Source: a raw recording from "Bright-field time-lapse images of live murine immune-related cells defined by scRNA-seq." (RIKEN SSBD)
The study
The depositors filmed single live mouse cells, then isolated them with an automated cell picker and assigned each cell's type by single-cell RNA sequencing. One set covers three cell lines (T cell, leukemia, hematopoietic progenitor); the other covers primary blood CD4+ T, CD8+ T and B cells.

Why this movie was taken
It is one of many in a collection pairing label-free images with sequencing-defined cell types, and was not chosen for any event. The cell was typed as the leukemia line; the three lines were imaged as a mixture (inferred from the file name). Greyscale bright field, Nikon Ti2-E inverted microscope, 20x objective, one focal plane. There is no reporter: brightness is optical contrast and depends on focus. 30 frames, 1 min apart, 0 to 29 min. The field is a 32 x 32 µm crop, enlarged 4x to 0.08 µm per pixel, so fine detail is limited; contrast is fixed and no frames were dropped or averaged. The crop appears re-centred on the cell in each frame (inferred), so travel across the dish cannot be read and surroundings may shift. Any other cell in view is of unknown type. No treatment, stimulus or control is recorded; medium, temperature and substrate are unknown.

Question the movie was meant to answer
No specific question is recorded; what do this cell's outline, size, internal texture and surroundings look like over 29 min, and do they change?

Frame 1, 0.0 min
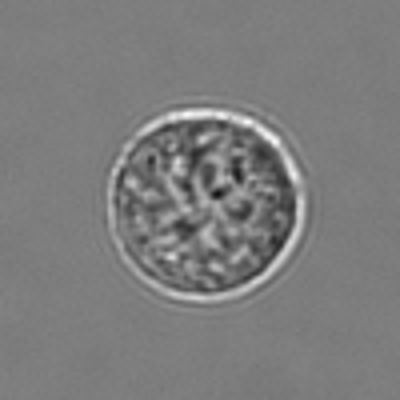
This is a single mouse leukemia cell, identified afterwards by sequencing. A round cell's shape reflects a balance: actomyosin cortex under the plasma membrane pulls the surface taut against cytoplasmic pressure. Roundness is not this line's usual form here, though. Three other cells of the line filmed in the same collection crawl, elongated and polarised, with a narrow rear and ruffling front. A smooth sphere therefore suggests a cell that has withdrawn its protrusions, and rounding for mitosis is the likeliest reason. Shape alone cannot prove it: a hematopoietic progenitor filmed in the same series also stays nearly round for 29 minutes without dividing. Nothing is being tested; the movie simply asks how stable this form is.

At the start the cell is nearly circular and about 15 µm across. The membrane is smooth and continuous, without blebs, a uropod or a leading edge, so the cell appears intact and unpolarised, and no neighbour touches it. The interior is densely mottled, as refractive-index differences among organelles and chromatin would produce. A few darker spots and ring-like outlines near the centre could be nucleoli, vacuoles or folds of the nuclear envelope; without a label, one focal plane cannot decide. I see no clear nuclear boundary, metaphase plate or furrow, so the cell-cycle stage remains open.

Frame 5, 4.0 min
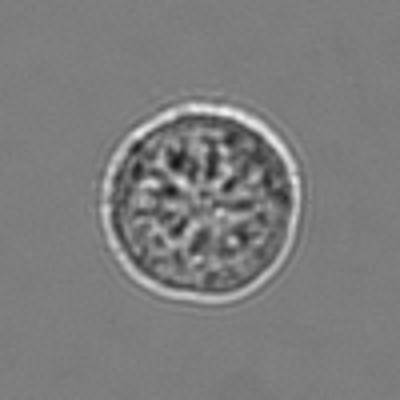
The cell keeps its overall form while its contents reorganise: it stays near 15 µm across and unpolarised, so cortical tension and cell volume seem to be in balance. The cortex is not perfectly rigid, because the margin now has faint flat facets and shallow bends, but these are small and could be ordinary fluctuations in actomyosin tension rather than the start of a protrusion.

The interior changes faster, though not uniformly. Over the first 3 min most of the mottling is replaced each minute, and the early spots and ring-like outlines cannot be followed. From 3 to 4 min much more of the pattern persists, and one compact dark body about 4 µm from the centre stays where it was. The cell therefore did not roll appreciably in that minute, and the rest of the turnover is probably organelles moving on motors or by diffusion, with slight focus drift added. The lost early marks are weak candidates for nucleoli, which should persist if the nucleus stayed put and which a mitotic cell would have dissolved.

By 4 min the texture looks roughly radial about the cell centre. Organelles aligned on microtubules could produce this, as could the optics of a sphere; no spindle or chromosome plate is identifiable.

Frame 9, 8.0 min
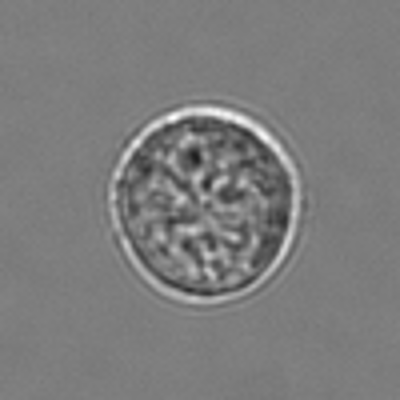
The cell's cortex keeps making small local adjustments and relaxing them. At 5 min the margin flattened along one side, with a slight corner at its end, and by 6 min that stretch had rounded out again. A brief local imbalance between actomyosin tension and cytoplasmic pressure is probably enough to explain this, and nothing grew into a bleb or protrusion. The cell is now slightly oval, narrower by under 1 µm on one axis, which a small shape change or a roll could produce without any loss of volume.

Inside, the dark body seen at 4 min is still in place at 5 min, when the radial pattern remains as strong as before; the pattern then fades, is lost by 7 min and is only partly back now. Pattern and granules change together, so turning or focus drift probably explains much of the loss, and it cannot be used for or against a spindle. A smoother, darker crescent lies along one side of the cell, as it did at 1 and 2 min. It may be organelle-poor cytoplasm, but its return on the same side also suits a slightly tilted or unevenly focused view. Cell-cycle stage remains open.

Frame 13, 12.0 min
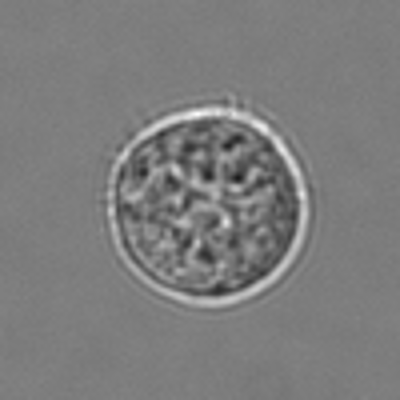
The cell's cortex now does something more than flatten and rebound: at 9 min one margin carries a shallow, thin-rimmed bulge, with a bright inner arc separating a narrow strip from the granular interior. This could be a small bleb, where membrane lifts off the cortex and cytoplasm fills the gap. In other cells, a cortex re-forms under such membrane and draws it back within 1–2 min (PMC4632591). Here the bulge is gone by 10 min, so retraction is plausible, but a tilted edge seen in one frame would look similar. A flat facet on another side softens over the next two minutes, and the narrower axis widens until the cell is nearly round again, slightly under 16 µm across.

The radial texture returns at 9 min almost as strongly as at 4–5 min, lingers in part at 10 and has dissolved by 12. A radial array that comes and goes over minutes could be organelles lined up on microtubules passing through focus; it does not show whether a spindle is present. Faint irregularities just outside the membrane at 12 min could be fine surface projections or adhering material.

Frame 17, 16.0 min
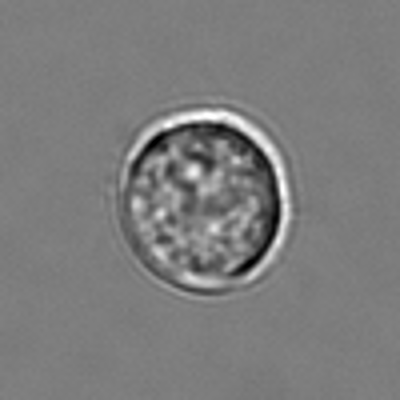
The cell's outline is now contracting steadily, unlike its earlier brief fluctuations: its mean diameter falls every minute after 12 min, from about 15.3 to just under 14 µm, and one axis narrows more than the other. If depth shrank in proportion, about a quarter of the volume would be gone. Mitotic lymphocytic leukemia cells of another mouse line do shrink in anaphase, but only by giving back the 10–20% they gained on rounding (PMC6534395). A better fit, still a guess, is that this round cell is in anaphase and elongating roughly along the viewing axis, so that we look down on its narrowing end. Water loss at the start of apoptosis is less likely, since the membrane stays smooth, without blebs or fragments.

The margin changes character mostly between 15 and 16 min. Much of the periphery gains a thick rim with a dark inner band, while along the opposite side the contrast reverses, with a bright arc inside a darker edge. Two parts of the cell surface therefore probably now lie at different heights, as a tilted, elongating body would place them. The membrane still looks continuous, and no furrow can be seen from this angle.

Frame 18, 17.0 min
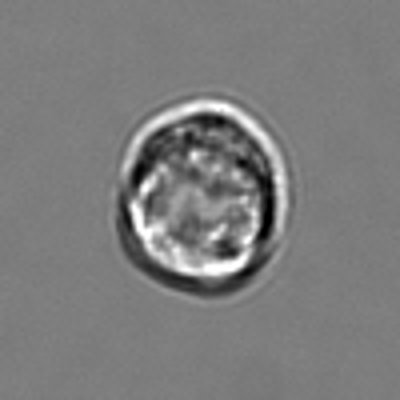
The cell now shows two overlapping outlines, so it has probably become two-lobed along an axis still steep to our view. Around one pole and down both flanks runs a thick rim with a dark inner band; around the other pole runs a rim of opposite contrast, bright inside and dark outside. The sharp bright arc continues partway up both flanks inside the first outline, as the edge of a second rounded body lying at another focal height would. The whole figure is ovoid, about 13.5 by just under 16 µm, because the two bodies no longer sit quite on top of each other.

In a round cell that has been narrowing for several minutes, the likeliest cause is late anaphase or early furrowing: the poles move apart and an actomyosin ring constricts the middle, which is hidden between the lobes. The regained length is then mostly the long axis tipping over, and true volume loss need not be invoked. A single ovoid cell, tilted and with a broad bleb, remains possible, since no furrow notch interrupts the outline. A smoother central area ringed by bright granules lies where the two bodies would overlap, so I would not call it a nucleus.

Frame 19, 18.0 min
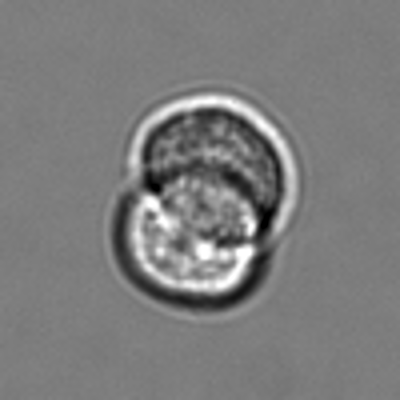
The cell is dividing: its two lobes now project side by side, with notches on opposite flanks, as a contractile ring of actin and myosin II would leave after the chromosomes separate. Each lobe is about 12 to 13 µm across, close to what two equal halves of a 15 to 16 µm sphere would measure, and no neighbour approached to explain a second body.

The furrow was probably not cut within this one minute. Each lobe's curved edge can be traced across the other, so both were already well rounded, and two discs of this size lying about 4 µm apart in projection would by themselves show a waist close to the one seen. More likely the furrow ingressed out of sight between the stacked lobes, during or soon after the narrowing from 12 to 16 min, and the pair has begun to topple sideways. Rims of opposite contrast fit lobes still at different heights. In another mouse leukemia line, cells likewise pass from a sphere through overlapping spheres in anaphase to a doublet (PMC6534395).

Chromosomes and the ring itself are not resolved, and the overlap hides how wide a bridge still joins the lobes. A giant bleb is less likely, because both lobes look granular.

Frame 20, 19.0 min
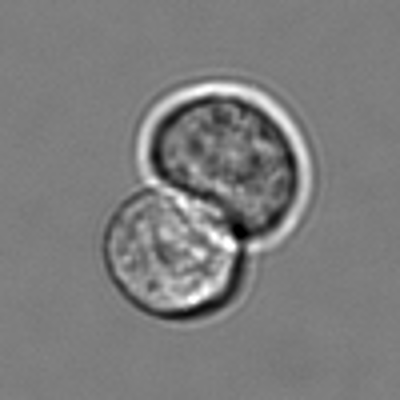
The two daughters are sliding apart in our view, mainly because the pair is toppling toward the image plane. Their overlap has shrunk to a narrow band, their projected centres have gone from about 4 to 7 µm apart, and the pair has lengthened from about 18 to 20 µm. The notch-to-notch waist narrows by nearly 2 µm, to about 10 µm, but two rounded bodies separating this far in projection would narrow it by about as much, so further contractile-ring constriction need not be assumed. Tilt also fits the rims: the lower daughter's is now thin and close to focus, while the upper one keeps its thick halo.

The daughters measure roughly 11 and 13 µm; the upper one's thick halo exaggerates its size, so this is not evidence of unequal division. Both stay granular, as expected if cytoplasm was shared about equally. A nearly continuous boundary now separates them, with the upper daughter flattened along it. The waist measures their apparent contact, not necessarily an open neck; a thin midbody bridge could be hidden there, so completed abscission is not shown. Re-forming nuclei cannot be identified.

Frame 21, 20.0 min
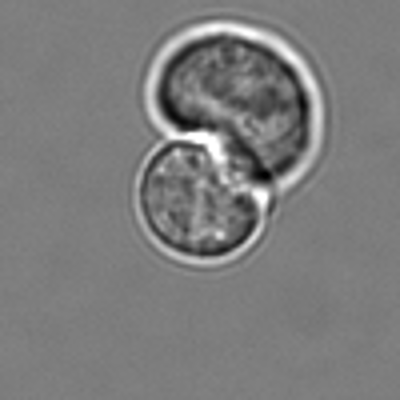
The daughters remain paired, and the cleft between them looks deeper from one side. A bright wedge now runs from one notch between the rounded surfaces, while a smaller one marks the opposite notch. Between them lies a granular zone about 4 µm wide, which may be the remaining cytoplasmic neck narrowed by unevenly ingressing actomyosin, although overlapping daughters could look the same. Abscission is not shown.

The separation seen up to 19 min has paused: the pair stays about 20 µm long, its projected centres stay about 7 µm apart and the notch-to-notch distance barely changes. The lower daughter's rim now has the same contrast polarity as its sister's, so their focal heights have become more alike. The pair has therefore come to rest partly tipped, or the daughters are being held close by the neck or by adhesion.

The lower daughter is rounder and only about 10 µm across, while her sister spans about 12–13 µm and curves around the junction. Unequal division is possible, but so are focus and orientation effects.

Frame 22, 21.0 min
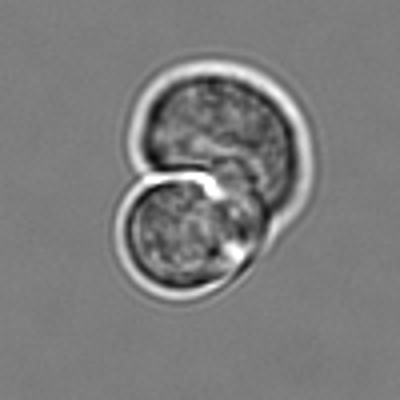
The daughters are still dividing, but the junction is changing shape more than it is narrowing. The cleft on one side reaches deeper, from about 5 to 6 µm, as one-sided furrow ingression or tighter rounding of the daughters would produce. The possible cytoplasmic neck between the two cleft tips stays near 4 µm, so the ring may have slowed there, or the daughters simply overlap. Abscission is still not shown.

A rounded lobe now lies over this junction: one edge arcs into the upper daughter, and the other bulges past the opposite cleft, whose bright wedge now sits inside the outline. It could be a bleb, where high furrow tension drives cytoplasm through weak cortex, as dividing cells elsewhere show, or one daughter rolling across the other. The pair's length does not change, so the event is local to the junction and gives no sign that the whole pair is tipping back out of the image plane.

The lower daughter now spans about 11 µm with the lobe included, so its smaller size at 20 min is weaker evidence for unequal division.

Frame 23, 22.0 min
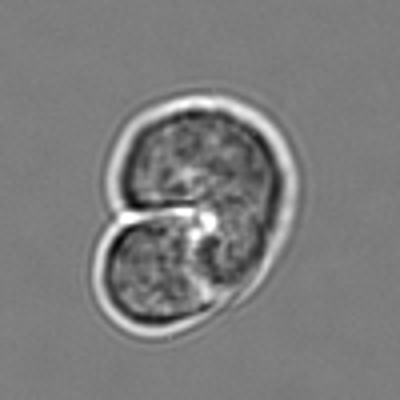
The daughters now look more completely partitioned, though abscission is still not shown. The deep cleft has lengthened from about 6 to 7 µm. From its tip a bright, uneven seam continues to the opposite wedge, crossing the zone I had read as a 4 µm neck. Ingressing furrow membrane could have closed much of that neck, but one daughter's edge lying over the other would look similar, and a thin midbody bridge would not be resolved.

The lobe now lies on the upper daughter's side of this seam. The edge that arced between them at 21 min has faded, so I was probably wrong to count the lobe with the lower daughter. The upper daughter may be bulging around its sister or rolling over it. Cytoplasm pushed through a still-open neck is also possible, since cortical tension imbalances do this in other dividing cells.

The lower daughter's visible part is only about 8–9 µm across, against 13–14 µm for its sister, so unequal division regains some support, although overlap could hide part of it.

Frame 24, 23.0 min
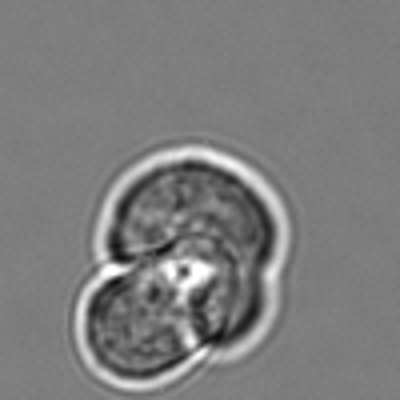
The daughters are reshaping or rolling over each other faster than they are separating. The lobe beside their junction now has a notch on each side, giving the pair three rounded outlines, while total length stays near 18–19 µm. A curved edge has reappeared across the upper daughter, with a smoother strip about 2 µm wide between it and the lobe's outer margin. This could be a broad bleb filled with organelle-poor cytoplasm, as unstable cortical tension produces during cytokinesis elsewhere, or one daughter's rim seen through the other.

The open cleft that reached 7 µm now narrows after about 3 µm and gives way to a dark, overlapping edge. The seam at 22 min was therefore weaker evidence of partition than I suggested. If the inner arc belongs to the lower daughter, she spans about 12 µm, and unequal division loses support.

A bright patch between them encloses a dark spot under 1 µm wide. Curved surfaces trapping medium could focus light this way; calling the spot a midbody would be a guess, and abscission remains unshown.

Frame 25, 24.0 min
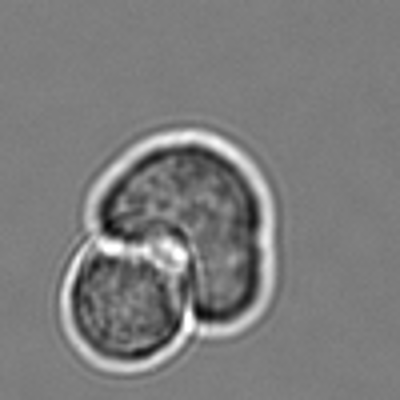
The daughters are now marked off more clearly, and the larger one is bending around her sister. The third lobe joins the upper daughter's granular interior without a boundary, and the outer notch between them has almost smoothed away, leaving a kidney-shaped cell about 14 µm long. A broad bulge of slack cortex could fill this way as pressure drives cytoplasm and organelles into it. Rolling could also have brought the lobe into clearer view.

The lower daughter is a compact circle about 9 µm across, so my 12 µm estimate at 23 min probably counted part of the lobe as hers. Unequal division regains support, although her depth is unknown.

A bright cleft runs about 7 µm between them, and a thin edge continues to the opposite wedge, as nearly complete furrow ingression would produce. At the bend, however, a bright looped patch about 2–3 µm wide lies under a smooth, dark-edged cap. This could be trapped medium, a small bleb or membrane around a remaining bridge, so abscission is still not shown.

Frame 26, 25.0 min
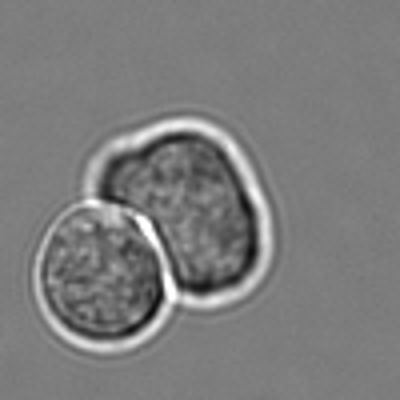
The daughters now meet along one smooth, unbroken boundary, so furrow ingression looks close to complete, and each is keeping its own shape. The bent junction of 24 min has straightened into a gentle arc. A bright cleft runs about 7 µm from one notch, and a thin edge carries it on to the other. The looped patch and its cap are gone within a minute, which suits a retracted bleb or displaced medium better than a stable bridge remnant. A midbody bridge would still be unresolved, so abscission is not shown.

The lower daughter is now nearly round and about 10–11 µm across, while her sister has become more compact, roughly 13 by 10 µm. My 9 µm estimate probably missed part of the lower daughter hidden by overlap, so unequal division loses support. Her rim is thin on one side, so rolling or tilt may have exposed her.

The upper daughter's cortex remains unsettled: a new shallow indentation sets off a granular lobe, 3–4 µm wide, beside the junction, probably where cortical tension is uneven.

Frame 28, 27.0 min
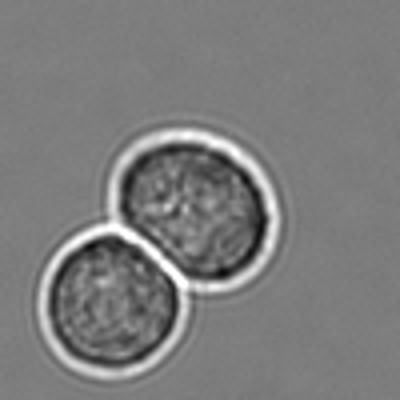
The daughters are settling into two compact, separate shapes as the unstable cortex of cytokinesis quietens. The upper daughter's side lobe merges into a faintly scalloped margin at 26 min, then smooths away, leaving her a rounded oval flattened against her sister. A more even actomyosin tension would do this; the lobe's granular contents probably flowed back into the main cell body.

The junction also shortens, from about 10 to 9 to under 8 µm, and becomes a straight, continuous bright seam, while the pair lengthens by roughly 1 µm. Rounding would peel the sisters' surfaces apart this way, although both rims now have similar contrast, so the pair has probably also rolled to lie more side by side. This clearer view strengthens the case for near-complete furrowing, but a thin midbody bridge would remain invisible and abscission is unproven.

The daughters measure about 11 µm and 12.5 by 11 µm, so my earlier suggestion of markedly unequal division was probably an effect of overlap. New nuclei cannot be identified.

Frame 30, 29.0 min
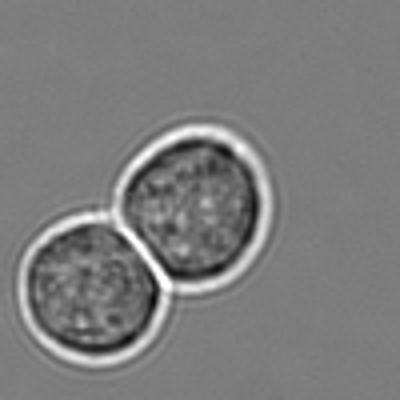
The daughters have settled into a stable pair, and their remaining changes are mostly relaxation. The seam stays straight and near 7 µm long, so the rapid peeling seen up to 27 min has slowed. The upper daughter, earlier stretched along the seam, becomes more nearly round, about 12 µm across, as an evening cortical tension would produce; her sister measures about 11.5 µm. Shallow flats on both outer flanks show that both cortices are still adjusting. The seam turns a little over 10°, so the sisters swing together as if attached, although surface adhesion would hold them as well as a midbody bridge. Neither has regrown the narrow rear or ruffling front that other cells of this line carry, so crawling has not resumed.

Two spheres of these sizes hold roughly the volume of the original 15 µm cell, which favours nearly equal division over water loss. In another mouse leukemia line, anaphase begins about 30 min after mitotic entry (PMC6534395), so the round cell at 0 min was probably already mitotic. In HeLa cells the bridge's microtubules are cut about 90 min after furrowing and the membrane later still (PMC10908825), so a bridge probably persists here, at least 11 min on. Neither that bridge nor re-formed nuclei can be identified.

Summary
A single mouse leukemia cell probably went through anaphase and furrowing here, with its division axis first pointing roughly along the line of sight. Three other cells of this line in the collection crawl, elongated and polarised, so the smooth sphere at 0 min was probably already rounded for mitosis, held by actomyosin cortical tension against cytoplasmic pressure. From 0 to 12 min this balance held: the cell stayed unpolarised and about 15–16 µm across, with brief flats and one possible small bleb at 9 min. From 12 to 16 min its outline narrowed steadily to just under 14 µm, as anaphase elongation along the viewing axis would produce. At 16–17 min its rim split into two overlapping outlines of opposite contrast, and by 18–19 min two rounded, granular lobes slid apart in projection. Toppling of a pair already furrowed out of sight accounts for this; constriction within that minute need not be assumed. From 19 to 25 min the junction changed unevenly, without clear lengthening of the pair until 22 min, while a lobe of the upper daughter bulged, filled and began to merge back. From 25 to 29 min the daughters rounded against a straight seam about 7 µm long, ending about 11.5 and 12 µm across. Chromosomes, contractile ring, midbody and new nuclei were never resolved, so abscission is not shown.

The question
Partly answered. Outline and surroundings are clear. A smooth, nearly circular cell (0 min) narrows (16 min), shows two outlines (17 min) and two lobes (18 min), passes through irregular shapes (20 and 23 min) and ends as two rounded cells in contact (29 min). No neighbour approaches, and the final pair has roughly the original volume if both stages are treated as spheres, so division fits better than shrinkage or an arriving cell. A second cell hidden beneath the first is unlikely but not excluded. Texture is answered poorly: a coarse mottling, radial at 4–5 and 9 min, gives way to finer granules, but focus and rolling could cause this. One dark granule holds its place from 3 to 5 min, so the cell was not always turning. Depth, true volume and cell-cycle stage are not measured.

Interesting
1. The moment of furrowing is hidden. The narrowing, the split rim and the lobes' crossing edges suggest that the furrow formed before 18 min along the viewing axis; confidence is moderate. A focal stack through such a cell, with labelled chromosomes and myosin II, would time anaphase and furrowing directly.

2. The upper daughter bulges beside the junction from 21 to 24 min and smooths by 27 min. This could be a bleb releasing pressure while cortical tension is uneven, or an early return of the protrusions this line makes when crawling. Confidence is moderate that she reshapes, low on mechanism, because rolling looks similar. Imaging myosin II and membrane in 3D, with and without mild myosin inhibition, would separate these.

3. The daughters look unequal at 20–24 min but nearly equal by 29 min. Overlap probably misled the eye, though cytoplasm flowing through an open neck could also even them out. Confidence in near-equal final size is moderate. Volume imaging with a cytoplasmic dye, plus photobleaching one daughter, would test size and exchange.

4. The sisters stay joined and swing together at 27–29 min, at least 11 min after furrowing. A midbody bridge or surface adhesion could hold them; I cannot tell which. Labelled tubulin and an ESCRT-III protein, or gently pulling the sisters apart, would help. The picked sample may also have contained both sisters; mitotic or early-G1 transcripts in its sequencing profile would show its stage.

